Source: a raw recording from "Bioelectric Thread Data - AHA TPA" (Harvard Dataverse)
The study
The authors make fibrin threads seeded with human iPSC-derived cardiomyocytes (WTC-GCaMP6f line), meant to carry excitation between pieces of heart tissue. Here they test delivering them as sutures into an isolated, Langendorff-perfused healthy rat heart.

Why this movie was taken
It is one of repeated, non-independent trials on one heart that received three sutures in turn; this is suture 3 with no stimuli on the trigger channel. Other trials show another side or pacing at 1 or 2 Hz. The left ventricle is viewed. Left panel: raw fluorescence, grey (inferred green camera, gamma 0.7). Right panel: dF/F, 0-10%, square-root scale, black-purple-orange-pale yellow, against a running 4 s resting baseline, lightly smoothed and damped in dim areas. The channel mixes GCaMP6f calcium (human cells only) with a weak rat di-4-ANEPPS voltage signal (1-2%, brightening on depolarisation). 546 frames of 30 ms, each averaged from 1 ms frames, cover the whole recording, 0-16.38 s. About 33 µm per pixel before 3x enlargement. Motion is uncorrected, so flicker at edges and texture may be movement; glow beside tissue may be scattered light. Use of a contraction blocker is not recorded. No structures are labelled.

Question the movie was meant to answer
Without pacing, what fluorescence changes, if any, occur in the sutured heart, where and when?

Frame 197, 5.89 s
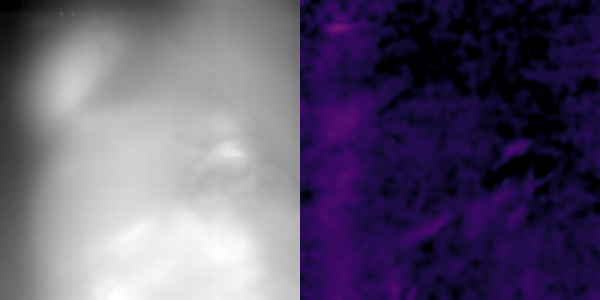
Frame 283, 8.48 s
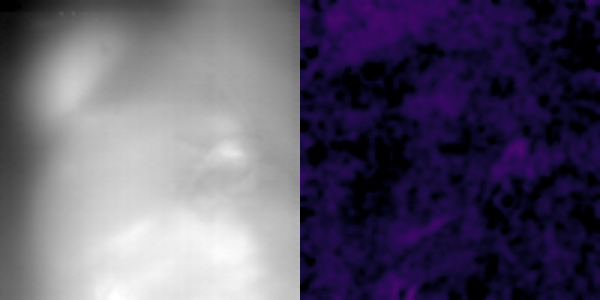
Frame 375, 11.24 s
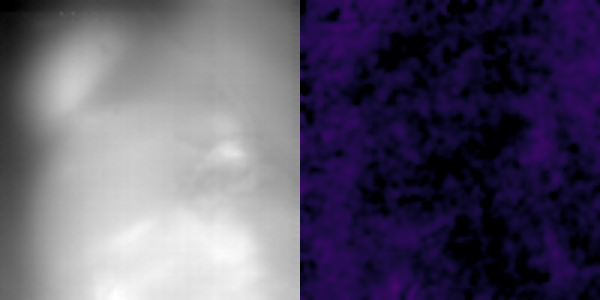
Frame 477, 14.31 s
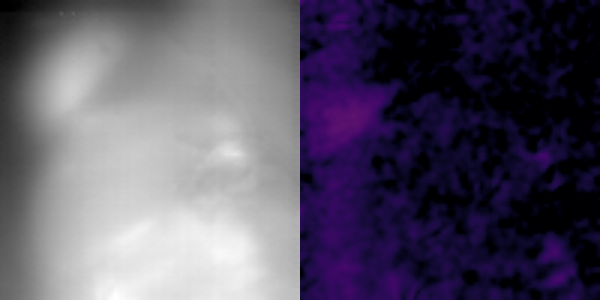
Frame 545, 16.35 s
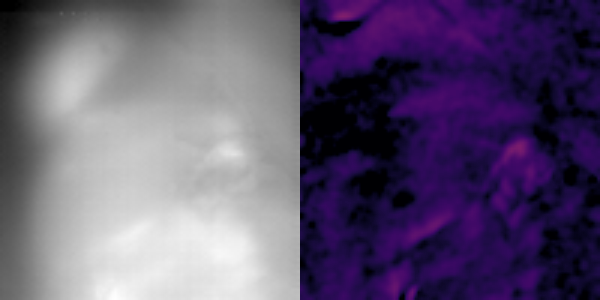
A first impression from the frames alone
The smooth step falls midway between the two whole-heart shifts, giving three onsets about 4 s apart. Seen: kymograph onsets lie near 7.1-7.2, 11.2-11.3 and 15.2 s. The first and third are displacement and the middle one is the smooth oval. All three follow a darker interval in the tissue above the suture. Inference: the notes treat the oval as separate from the mechanical cycle, but its timing would fit the opposite phase of an about 8 s perfusion or bath cycle that moves the tissue in depth instead of sideways. The spacing also equals the 4 s baseline window, so a processing echo must be excluded. With only three events, this could be coincidence.

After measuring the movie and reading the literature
Eight-second heart shift; mid-cycle glow probably coincidence
The perfused heart shifts about every 8 seconds in all five recordings, but a soft 1% brightening halfway between two shifts was clear at only one of ten halfway points and then stayed, so the even timing is probably chance.

First the limits. The perfusion-cycle idea needs mid-cycle steps in other recordings and a pump or bath log. No log exists, and five of the nine other mid-cycle times give weak nulls, from border motion. The result is therefore a probable coincidence, not a proven one.

The reader is right that three brightenings along the suture begin about 4 s apart. Displacement resets fall near 7.2 and 15.3 s, and a smooth oval rises at 11.24 s. They differ in kind. The first and third are slight whole-heart slips, with matching texture-edge maps (r = 0.93). The middle one is featureless, peaks just above the suture and shows no shift beyond 0.02 pixel.

The slips belong to a sawtooth in which the heart creeps for about 8 s and snaps back. It appears in 5 of 5 movies, two resets each, at intervals of 7.9-8.3 s across two measures, paced or not. Smaller extra drops occur in two movies. The constancy suggests the rig, such as a siphon or bath-level cycle; that cause is untested.

The oval probably does not belong to this cycle. It is clear at 1 of 10 mid-cycle times. The preceding one in the same movie is blank, as are three in other movies; at the other five no matching oval is seen, but border blobs approach the detection level. Nor does it act like one phase of an oscillation: relative to neighbouring tissue it stays about 1% brighter to the end, through the next slip. One event falls this close to mid-cycle about one time in ten.

The display's 4 s baseline did not create the onset, which is in raw fluorescence and shifts by at most 0.15 s with 2-8 s windows. It does create most of the apparent fade, making a lasting step look like a 2 s pulse.

What the step is remains open. Paced human cells in both paced movies give 30-45% transients that fall within about a second, unlike a lasting 1% rise. Rat beat amplitude in the oval is unchanged, over 9 beats before and 10 after. Suture texture may brighten in proportion, at only 2.6 standard errors, which leans to fluid or debris in the light path. Against a simple all-at-once change, the onset seems to move from the top edge to the middle within about 0.15 s. A fluid edge or a sustained calcium rise could each do that.

The record mentions none of this, and no source paper was found. The nearest opened paper, PMC10952556, describes motion artefact in beating-heart mapping.

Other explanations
1. Depth phase of the 8 s cycle (the reader's idea). For: phase 0.49; sharpness at the suture rises 0.76%, though a control changed by 0.42%. Against: clear at 1 of 10 mid-cycle times, no return through the next reset. About 10%, because five nulls are weak and the same tissue was rarely testable.
2. Echo of the 4 s baseline. For: 4 s spacing. Against: in raw and fixed-baseline traces, onset within 0.15 s for 2-8 s windows. Under 2% for the onset; it does make most of the fade.
3. Calcium rise in buried human cells. For: smooth glow beside the suture, fast onset, r = 0.66 with the glow at the start, and a possible downward spread. Against: no decay in 5 s, whereas paced graft transients in 2 of 2 paced movies are 30-45% and fall within about a second; the peak is about 13 px above the bright spot. About 25%.
4. Local rat depolarisation. For: the dye brightens on depolarisation. Against: beat amplitude in the oval 0.51 +- 0.05% (9 beats) before, 0.54 +- 0.04% (10 beats) after. About 7%.
5. Video compression. Against: seen in the dF/F panel. Under 2%.
Rivals 3 and 4 and an optical change concern what the step is; each is compatible with chance timing.

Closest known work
PMC10952556 (opened, passages read) is nearest. Same: tissue motion across uneven dye and light gives false fluorescence change, and 2D tracking misses out-of-plane motion. Differs: contraction, not an 8 s shift. Left as new: only the description of this rig's slow shift and one unexplained step, neither a biological result.
PMC4498815 (opened, passages read): GCaMP3 human grafts in Langendorff rat hearts arrested with BDM. Differs: 4-week implants; the passages read describe no lasting step.
PMC6004416 (opened, passages read): human cardiomyocytes on fibrin microthreads, Fluo-4 conduction in vitro; no heart delivery.
Not opened, openings only: PMC7264405, PMC5003011, PMC11957252.

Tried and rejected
Texture-gradient, focus and scale regression: explains most of the shifts, little of the oval, but control maps show R2 is a weak statistic. Sharpness as a depth measure: changes of 0.8% or less at events, 0.4% in a control, so inconclusive. Rise-and-decay fit: 5 s decay, and the surround ratio does not fall, so a 1-2 s transient was dropped. I first dismissed a travelling onset; with beats removed the top-to-middle delay remained, so that rejection is withdrawn. Step-removal check: offset by the declining baseline, but no rise after 11.24 s. Whole-field blob search at mid-cycle times: recovers an injected step at 0.46-0.63, but it is not specific, since resets, drift and graft beats give larger blobs (main 0.75 at 8.1 s, 022 up to 1.67).

